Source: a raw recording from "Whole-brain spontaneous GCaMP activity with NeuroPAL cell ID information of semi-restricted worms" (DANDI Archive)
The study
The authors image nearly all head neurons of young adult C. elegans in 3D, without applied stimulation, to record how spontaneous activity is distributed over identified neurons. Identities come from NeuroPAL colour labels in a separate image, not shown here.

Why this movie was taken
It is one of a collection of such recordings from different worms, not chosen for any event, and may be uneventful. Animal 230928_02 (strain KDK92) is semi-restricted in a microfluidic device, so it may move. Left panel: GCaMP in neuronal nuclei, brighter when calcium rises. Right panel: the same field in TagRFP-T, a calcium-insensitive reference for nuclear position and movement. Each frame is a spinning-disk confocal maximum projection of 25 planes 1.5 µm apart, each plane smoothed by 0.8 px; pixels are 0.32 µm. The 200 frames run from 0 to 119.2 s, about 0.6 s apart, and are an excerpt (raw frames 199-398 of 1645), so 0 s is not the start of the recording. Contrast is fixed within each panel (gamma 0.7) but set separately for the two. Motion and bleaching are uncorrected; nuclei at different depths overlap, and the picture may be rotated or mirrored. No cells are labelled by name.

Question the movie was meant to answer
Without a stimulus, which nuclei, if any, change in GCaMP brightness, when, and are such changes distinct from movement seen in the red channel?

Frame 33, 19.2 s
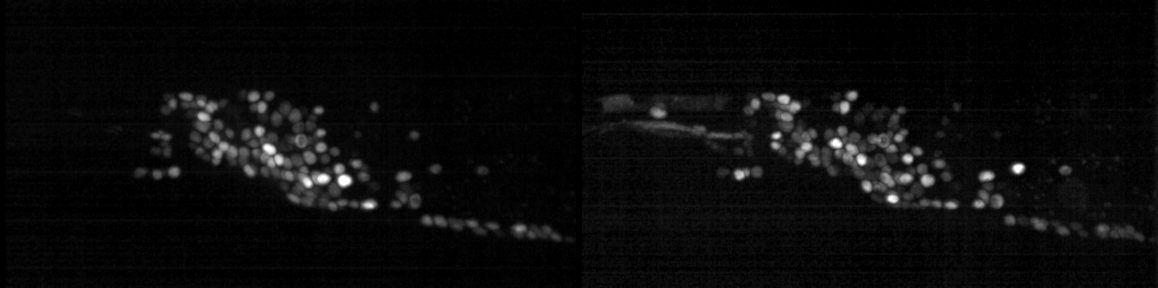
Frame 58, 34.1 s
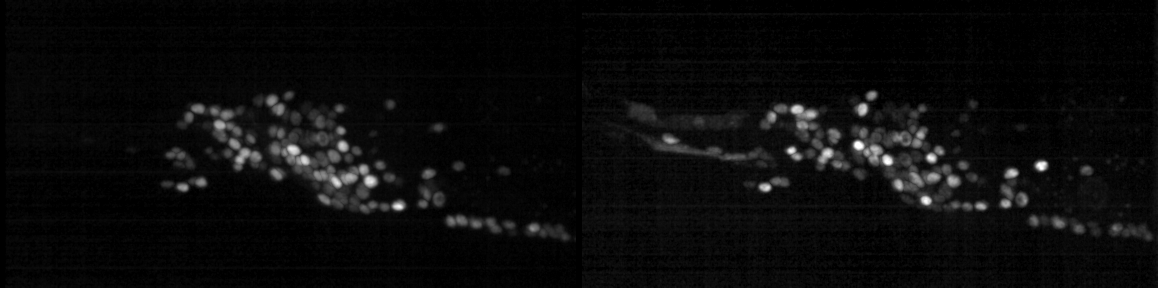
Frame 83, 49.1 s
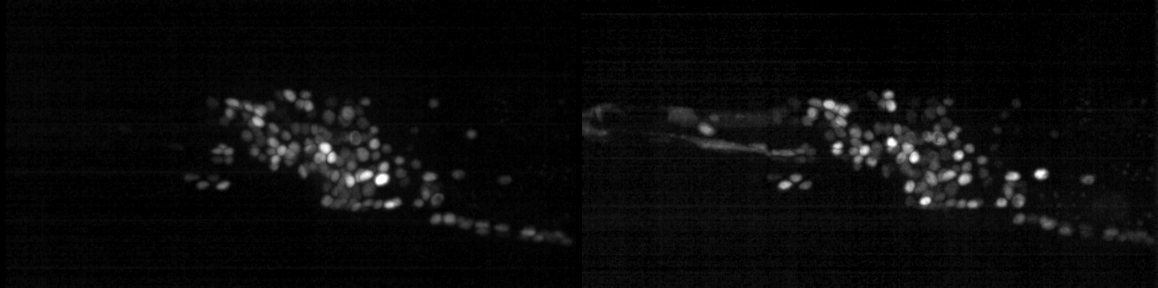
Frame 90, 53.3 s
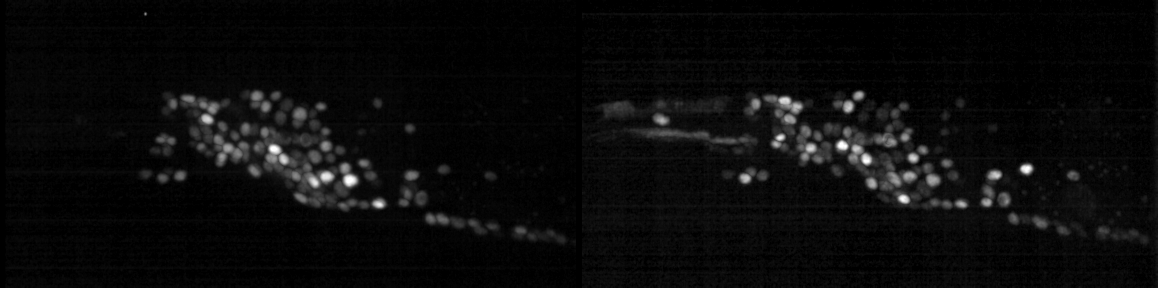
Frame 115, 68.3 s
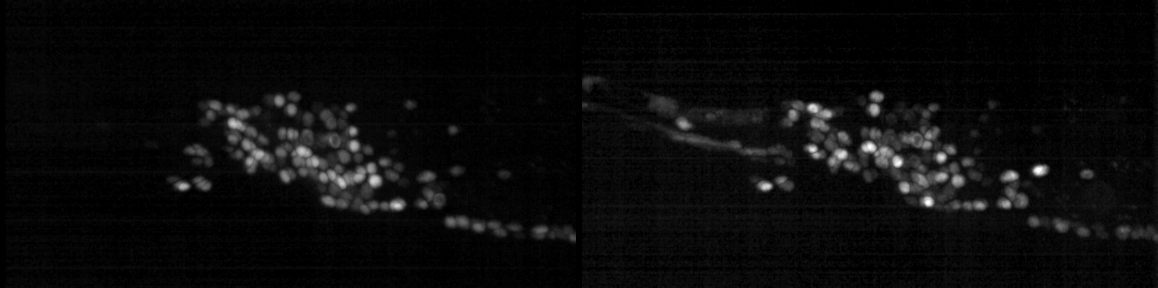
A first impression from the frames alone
One neuron of the second group rises before the first group falls, in all three exchanges. From the notes' readings, this neuron passes half its peak about 5-9 s before the posterior ventral neuron is half down, so both are high together for seconds. The anterior-ganglion neuron follows later. Simple instantaneous mutual inhibition predicts little overlap. Inference: this neuron, or its input, may belong to a slow process that ends the first state. Display clipping of the posterior ventral neuron makes its fall look late, and three exchanges are few.

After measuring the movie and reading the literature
An early head neuron also follows small movements
In one resting worm a head neuron brightened 4 to 7 seconds before a chosen neuron of the opposing group dimmed, in three of three switches, but it also brightened with small head movements that no switch followed, so its early rise does not show that it causes the switch.

The tests that would settle the mechanism could not be run: no NeuroPAL identity, no full-length 3D traces and no perturbation. What follows concerns timing in one animal.

The unstimulated worm's head neurons alternate between two opposed groups about every 30 s. The first reader claimed that one second-group neuron rises 5-9 s before a posterior ventral first-group neuron is half down. After registration on the red channel, and with unclipped rim pixels for the clipped ventral nucleus, the lead is present in 3 of 3 exchanges: 6.9, 4.2 and 4.8 s, so only one falls within 5-9 s. Allowing for slow indicator decay leaves 3.0-7.2 s. The anterior-ganglion neuron is later in 3 of 3. Red signal in the early neuron varies by 5.7%, green by 56%.

The neuron is not alone. Six other nuclei lead by 3-5.4 s in whole-trace correlation, and one first-group cell begins to fall within 2 s of the early neuron's rise, once before it. So the broader title, rising before the first group falls, is not supported.

It also brightens with movement. Seven of seven detected tilts of the ganglion come within 1.8 s of a peak in its rate of brightening; two of nine such peaks lack a detected tilt. Two rises within an established first state (41.3 and 107.2 s) had tilts as large as those at exchanges, but no exchange followed. The rise is therefore not sufficient. Whether it contributes is untested. Movement is not a clean answer either: other second-group cells follow tilt as well, one better than this neuron, the order of movement and calcium changes with the analysis, and some movement measures were not significant.

Among five other animals, with cells matched only by position, one shows a clear lead at its single exchange, one is mixed (4 leads, 1 tie, 1 lag) and three do not show it.

Projection could hide a nucleus directly above or below the early one; stable centroids exclude only a lateral neighbour. Averaging over disks and smoothing blur times by about a frame or two, less than the leads over the ventral nucleus but comparable with the gap to the first-group cell. The excerpt holds 200 of 1,645 volumes, so three exchanges may not be typical.

The nearest paper opened is PMC7014571, with fast head motor oscillators nested in slow command states; PMC6624016 already shows that switches are foreseeable. What remains is this one lead, with two counterexamples to sufficiency: a new case of a known kind.

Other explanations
1. Q or its input is a slow process that ends the first state (first reader). For: leads PV in 3 of 3. Against: 2 rises in an established first state with no exchange; several other cells lead; a first-group cell begins to fall as early, once earlier. Those failures exclude sufficiency, not a contributing role. Probability 0.2. Test needed: perturbation; not possible here.
2. Phase order only: Q is an early cell in a loop of about 30 s. For: advanced on rise and fall in 3 of 3; known loops. Against: isolated rises at 41.3 and 107.2 s. Probability 0.2; compatible with the best reading.
3. Clipping or indicator decay makes PV look late. Clipping added only about 0.6-1.0 s; 3.0-7.2 s remain after both corrections, though the decay constant is assumed. Probability 0.04.
4. Movement, overlap or projection artefact in Q. Against: red CV 5.7% against green 56%, stable centroid. A nucleus directly above or below cannot be excluded. Probability 0.04.

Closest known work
Nearest: PMC7014571 (opened, passages). Slow command states with faster head motor oscillators nested in them; SMDD/RMED and SMDV/RMEV/VB01 oscillate in antagonism with head bends. Same: movement-linked head cells within slower states. Differs: identified cells, SMD oscillation mainly in forward states. What is left: a lead over an opposed cell at 3 of 3 exchanges, with 2 rises that no exchange followed, in one animal; the passages I read do not report it, but I did not read the full paper.
PMC13661047 (opened, passages): anticorrelated AVA and RME clusters and faster SMDD/SMDV clusters in restrained worms given stimuli. No movement readout or lead in the passages.
PMC6624016 (opened, passages): phase along neural loops predicts motor commands up to 30 s ahead. Same: switches are foreseeable; differs: population model.
PMC8570696 (opened, passages): RIM and the cells that shape reversal transitions; mainly behaviour.
PMC6010301 (opened, passages) and PMC4854516 (opened, passages): SMDD and RMED/V calcium follows head bends; no command exchange.

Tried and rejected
Clipping: rejected as the main cause. Indicator decay: rejected for assumed constants of 2-6 s. Two laterally offset nuclei: rejected by centroids. Head-process angle as driver: weaker (r=0.54). Sum of four other cells: leaves 25% of Q's variance, correlating 0.43 with head angle.
Went against the movement reading: Q itself correlates little with ganglion tilt at zero lag (0.18), only its rate of rise does; the raw displacement and shortening of the ganglion show almost no zero-lag correlation with Q (0.00, 0.05). In other movies the candidate's rate of rise against tilt is 0.45 (015), 0.41 (020), -0.09 (017), -0.03 (019), 0.14 (022) at zero lag, with no null.
My first version called the rise 'graded' and counted the 1.8 and 51.5 s events; I have withdrawn both. A background registration job failed and was redone.

